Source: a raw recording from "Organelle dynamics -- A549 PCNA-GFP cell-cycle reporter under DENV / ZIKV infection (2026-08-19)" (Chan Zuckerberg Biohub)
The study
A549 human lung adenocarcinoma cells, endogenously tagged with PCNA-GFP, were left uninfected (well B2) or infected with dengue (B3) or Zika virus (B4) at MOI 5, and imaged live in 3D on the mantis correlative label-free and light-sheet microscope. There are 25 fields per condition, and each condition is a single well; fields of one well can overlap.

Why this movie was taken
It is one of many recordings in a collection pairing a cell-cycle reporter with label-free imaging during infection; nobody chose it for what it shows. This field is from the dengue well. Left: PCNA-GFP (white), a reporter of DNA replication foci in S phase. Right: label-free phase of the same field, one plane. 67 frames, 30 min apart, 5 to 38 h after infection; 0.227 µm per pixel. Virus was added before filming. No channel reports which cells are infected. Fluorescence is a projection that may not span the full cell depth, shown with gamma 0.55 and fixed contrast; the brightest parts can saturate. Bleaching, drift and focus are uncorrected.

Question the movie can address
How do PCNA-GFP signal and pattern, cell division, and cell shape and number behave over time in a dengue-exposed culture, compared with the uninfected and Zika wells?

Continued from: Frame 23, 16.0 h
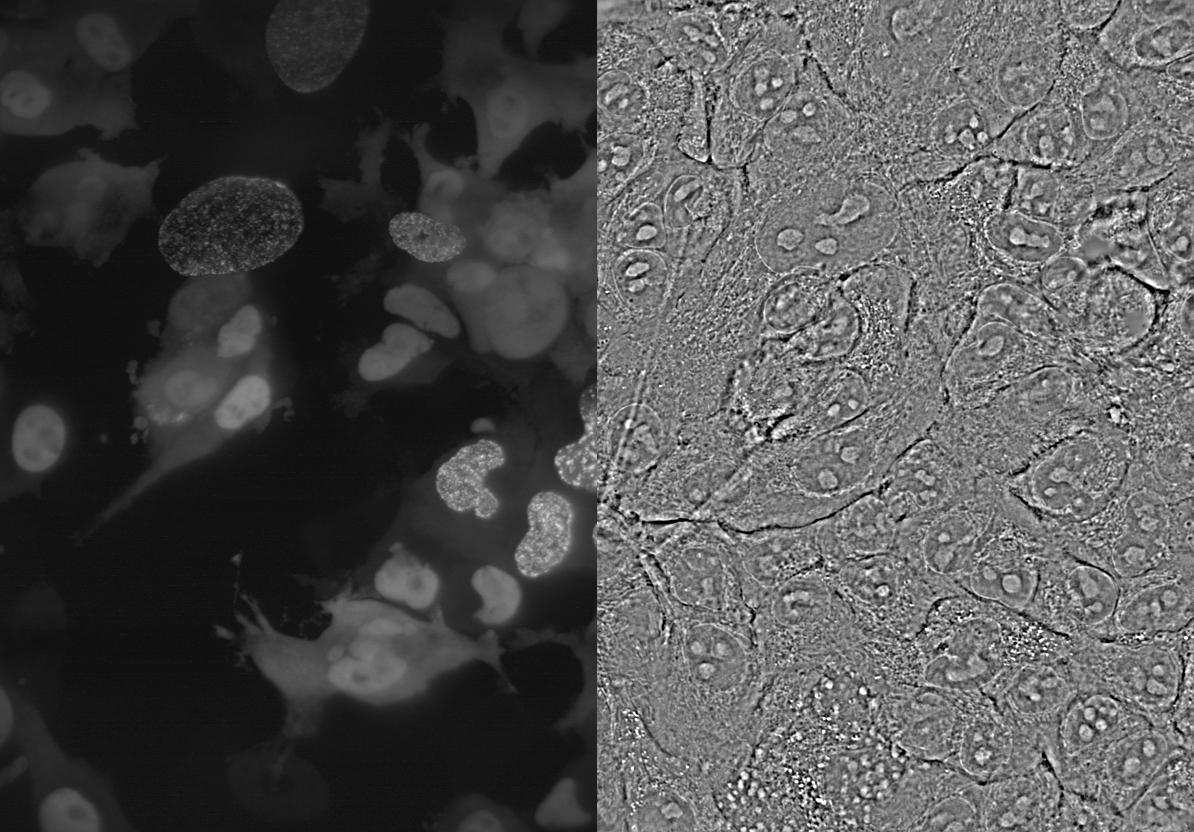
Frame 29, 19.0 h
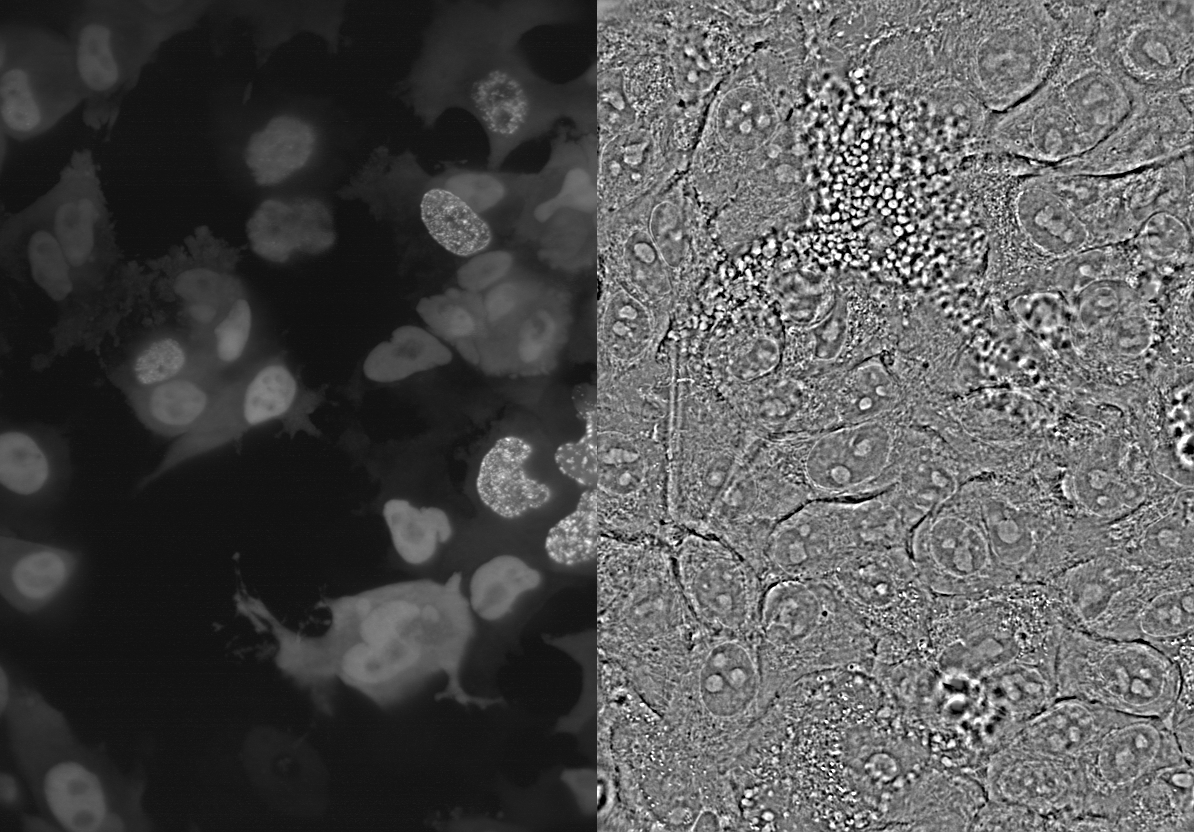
The slowest replicators in the sheet die before finishing S phase. Both giant nuclei still carry weak foci at 18.5 h, after at least 13.5 h of speckling. Within one step, both shrink to about half their diameter and turn smooth, while phase shows the surrounding cytoplasm break into a mass of blebs or vesicles. Such abrupt nuclear condensation suggests apoptosis, and its synchrony suggests the two nuclei shared one binucleate cell. Their earlier dimming may therefore have been partly failing replication. Replication stress or infection could be the cause; this movie cannot separate them. A second blebbed body, with little PCNA, has persisted lower in the sheet since 17.0 h.

The mitotic sphere becomes several lobes by 16.5 to 17.0 h, then smooth nuclei reappear in a crowded cluster, so it left mitosis, but the daughter number is unclear.

Other cells keep replicating. New foci appear in a nucleus of the cluster below the giant cell. By 18.5 h they also fill a nucleus near the upper margin, smooth until then and probably a daughter of the division there at 12.0 h. That daughter crossed G1 in about 6.5 h, so a cell born in this exposed culture can start a new genome copy. The lobed nuclei remain strongly speckled.

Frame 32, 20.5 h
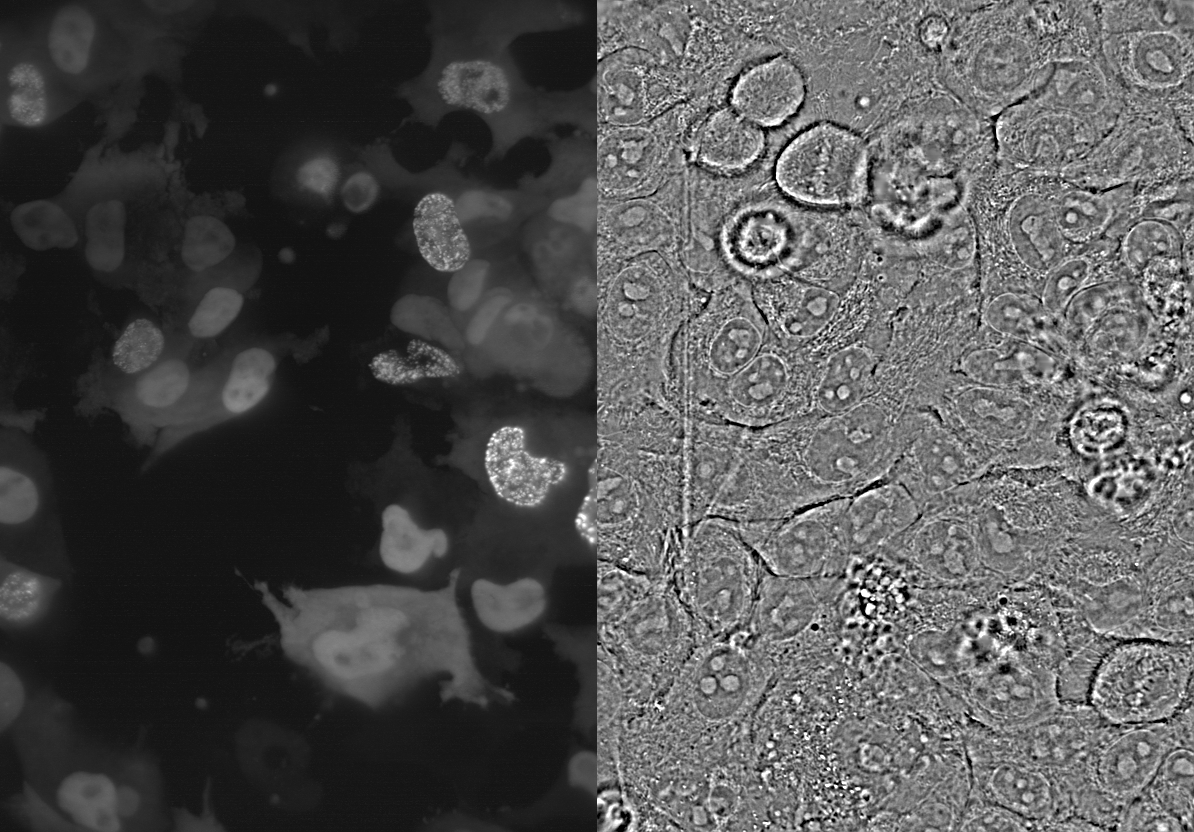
The giant-nucleus cell completes its collapse while neighbours keep dividing. Its two nuclei shrink further into small, smooth bodies by 19.5 h, and its spread of blebs draws into one compact rounded mass by 20.5 h, supporting apoptosis of a single binucleate cell. Other blebbed bodies appear nearby, so death is becoming more frequent here, though virus cannot be separated from other stress.

Cells with little PCNA-GFP still divide: in phase, one rounds by 20.0 h and is two daughters by 20.5 h, next to another whose chromosomes form a likely metaphase plate.

A smooth, notched nucleus dims with faint dots at 19.5 h, then by 20.0 h holds bright foci on dark nucleoplasm and crumples. Ordinary S entry would not be expected to deform the nucleus; loss of free PCNA or damage-related loading is possible.

Two left-edge nuclei gain foci, probably entering S. The lobed nucleus has stayed speckled for about 14 h, so the giants were not uniquely slow.

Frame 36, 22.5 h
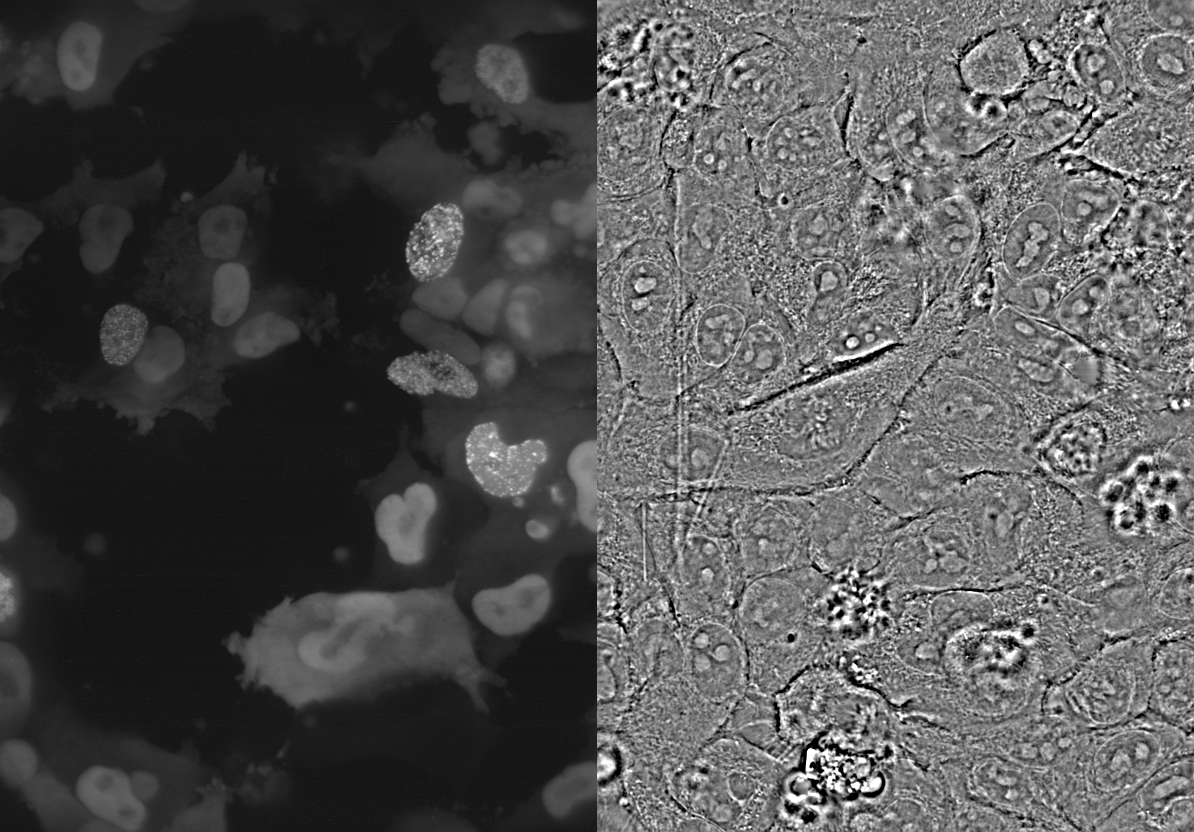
The slow replicators part ways: the binucleate giant died, but the lobed nucleus now appears to be finishing its genome. Its foci grow coarser through 22.0 h; by 22.5 h most are gone and PCNA fills the nucleoplasm, as clamps come off DNA after about 16 h of S phase. Prolonged replication is therefore not necessarily fatal. A right-edge nucleus makes the same change faster, from large foci to smooth by 21.0 h.

The crumpled nucleus reopens into an oval with finer, more even speckles. That weakens my earlier damage reading and favours S phase in a transiently squeezed nucleus.

The rounded daughters and their metaphase neighbour have flattened by 21.0 h, so mitotic exit continues, although I cannot trace the neighbour's daughters.

Death also continues. A PCNA-poor, vesicle-packed cell low in the sheet collapses into a refractile, blebbed mass by 21.5 h, and another such body appears at upper left by 22.0 h. The giant cell's condensed nuclei are no longer visible, probably detached or degraded. Infection remains only one possible cause.

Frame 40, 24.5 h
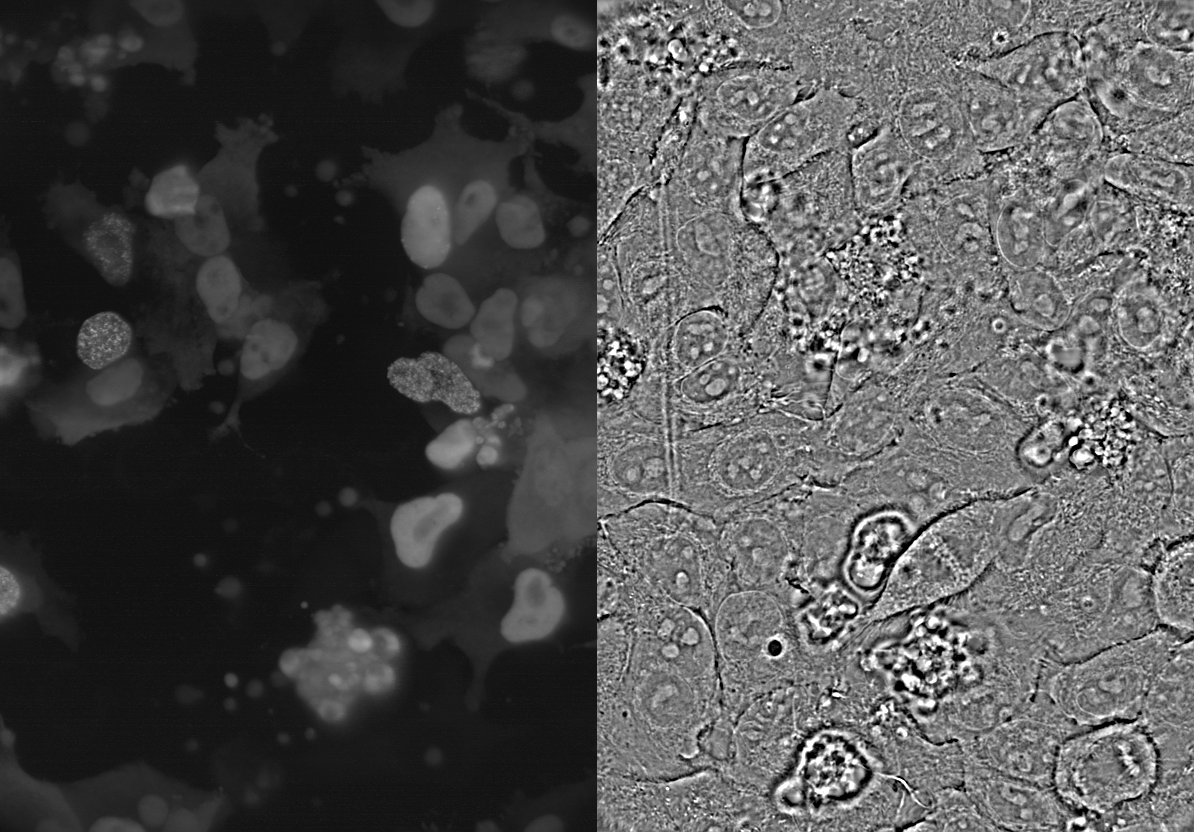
Death now overtakes two cells with long, visible histories. The lobed nucleus unloads most of its PCNA by 23.0 h and keeps only sparse dots through 24.0 h, then shrinks within one step into a small, smooth body beside a cluster of blebs. It apparently died at or near the end of replication, so my statement that prolonged replication was not fatal holds only for its S phase. The spread, cytoplasm-rich cell contracts by 23.0 h and breaks into PCNA-containing lobes by 24.5 h. Both look apoptotic; infection and other stresses remain possible causes.

Replication still proceeds normally nearby: the nucleus above gathers fine foci into large ones by 24.0 h and is nearly smooth by 24.5 h, probably in G2. A left-hand nucleus gains speckles, probably entering S. The smooth right-edge nucleus probably enters mitosis, its PCNA filling a sphere by 23.5 h, but I resolve no daughters. Two PCNA-poor cells are also in mitosis: one at lower right rounds around a likely chromosome plate, and at 24.5 h another, between the dying lobed and spread cells, is crossed by a clear metaphase plate. So cells divide within a cell's width of those that die.

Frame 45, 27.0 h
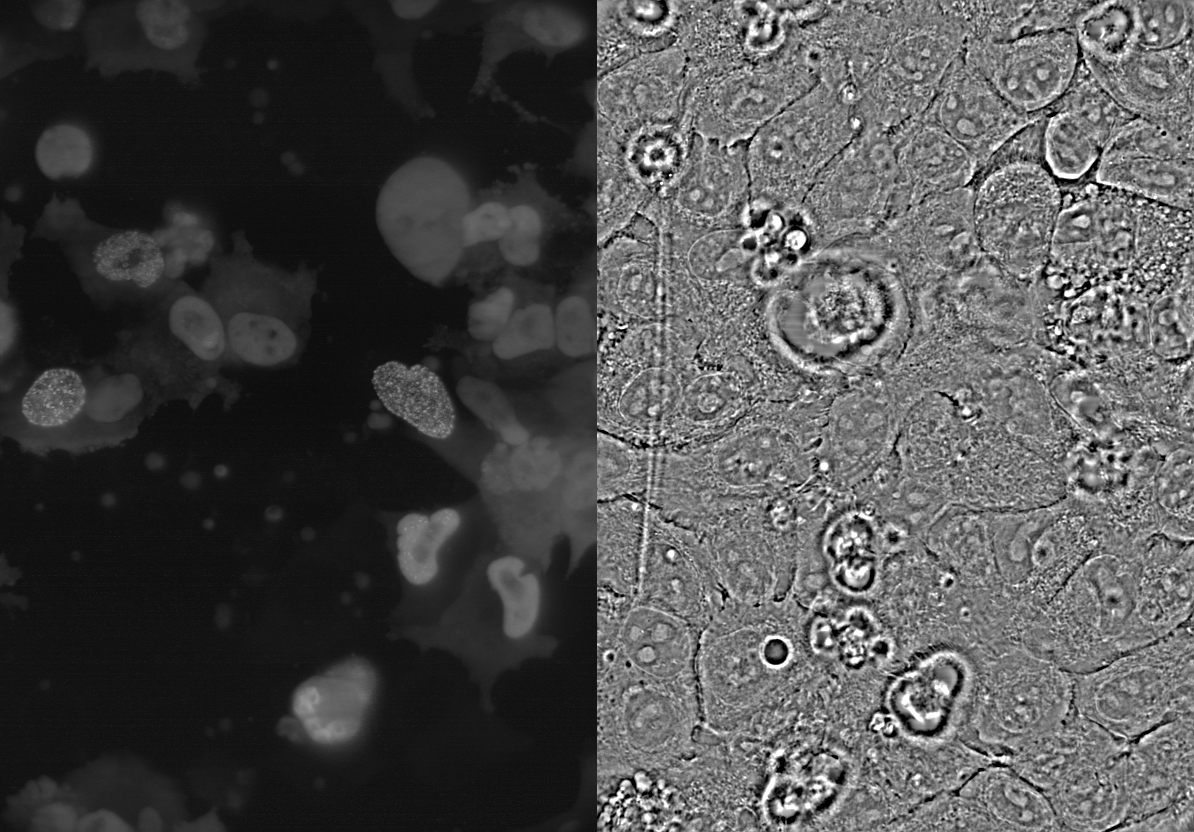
Division and death continue together, and PCNA-poor cells supply most of the divisions. The plate-bearing cell above the collapsed spread cell is two rounded daughters by 25.0 h. At 25.5 h a sister pair near the upper margin holds one condensed chromosome bar in each cell, as in telophase, and at 26.5 h another cell at mid-height carries a likely metaphase plate. Among PCNA-expressing cells, the large nucleus nearly smooth at 24.5 h stays intact through 26.5 h. By 27.0 h its outline is gone and PCNA fills a big rounded cell, so its envelope has probably broken down after a G2 of about 2.5 h, close to earlier cells.

Death takes several forms. The lobes of the collapsed spread cell draw into one compact, refractile, PCNA-bright body. A bright, angular nucleus in a spread upper-left cell dims by 25.0 h and ends in a blebbed cluster by 27.0 h. Beside it, a vesicle-packed, PCNA-poor cell rounds by 25.5 h into a large sphere with a clear space around granular contents, which suggests swelling or vacuolation rather than simple apoptotic shrinkage. The lobed cell's condensed nucleus loses its PCNA, perhaps by leakage. Infection could contribute, but is unmarked.

At least three nuclei remain densely speckled, still replicating; a bright indented nucleus shows its first few dots at 27.0 h, possibly S entry.

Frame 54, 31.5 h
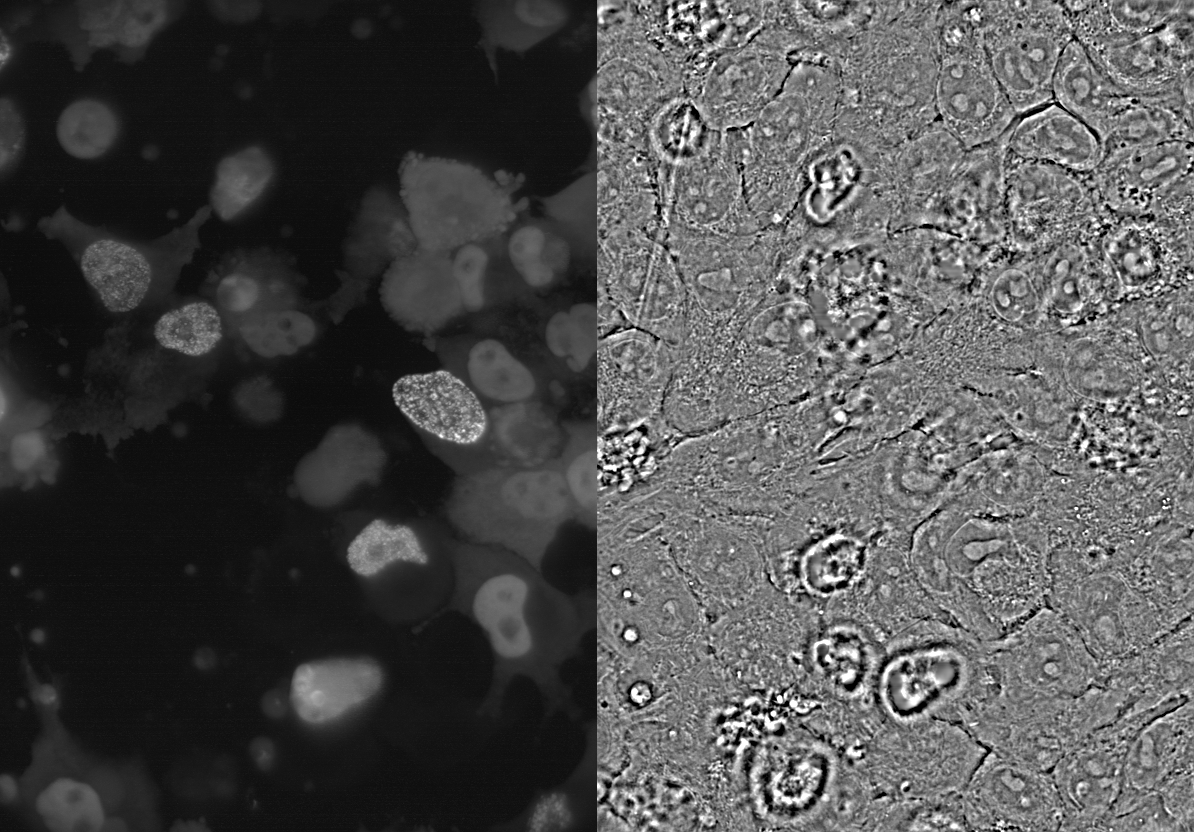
Replication keeps starting while mitotic exit and survival look less secure. The indented nucleus with a few dots at 27.0 h is densely speckled by 27.5 h, confirming S entry. A smooth nucleus farther left gains foci by 28.0 h, crumples, then reopens by 31.0 h. As with the earlier crumpled nucleus, squeezing need not mean death. The large oval nucleus enlarges and brightens through ongoing S phase.

The big mitotic cell has split into two ruffled bodies by 27.5 h, within one step of envelope breakdown. Earlier daughters regained PCNA-rich nuclei in about 1 h, but these show no PCNA-enriched nucleus by 31.5 h. Phase shows rounded nuclei with nucleoli at both positions by about 31 h, so the nuclei may have re-formed while PCNA stays cytoplasmic; flat neighbours under the ruffled bodies could also supply those outlines.

The vacuolated sphere loses its sharp edge by 28.0 h and becomes a granular, blebbed mass, suggesting rupture after swelling. Nearby, a small rounded body with a PCNA-rich rim shrinks and vanishes by 29.0 h, probably another death. Infection remains unmarked as a cause.

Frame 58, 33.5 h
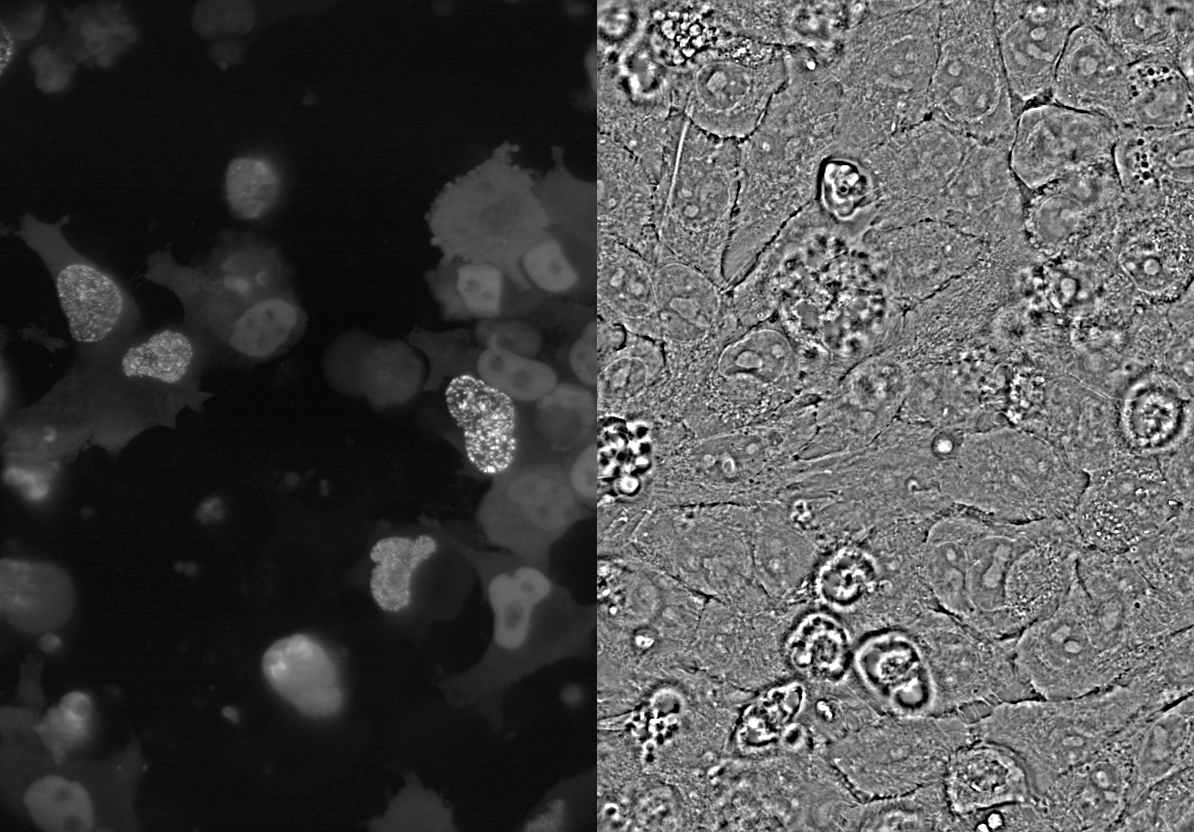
Replication continues in the surviving cells, while a recent division still looks incomplete and dead cells linger. All four prominent S-phase nuclei stay speckled. In the large oval one, which becomes elongated and indented, PCNA gathers into brighter, coarser foci by 33.5 h, probably as it moves toward later-replicating chromatin. The indented lower nucleus keeps dense, fine speckles after about 6 h of S phase, despite deforming further.

The bright, refractile body below it is the remains of the spread, cytoplasm-rich cell that collapsed between 23.0 and 24.5 h, not a mitotic cell. It still holds much PCNA and bright inclusions about 9 h later, so its GFP has not leaked away as quickly as from other dead cells. The upper product of the 27.0 h division also remains ruffled without a PCNA-enriched nucleus, which keeps its recovery in doubt.

In the granular mass left by the vacuolated cell, the compact PCNA body fades, consistent with leakage after rupture. I confirm no new division, and infection remains unmarked.

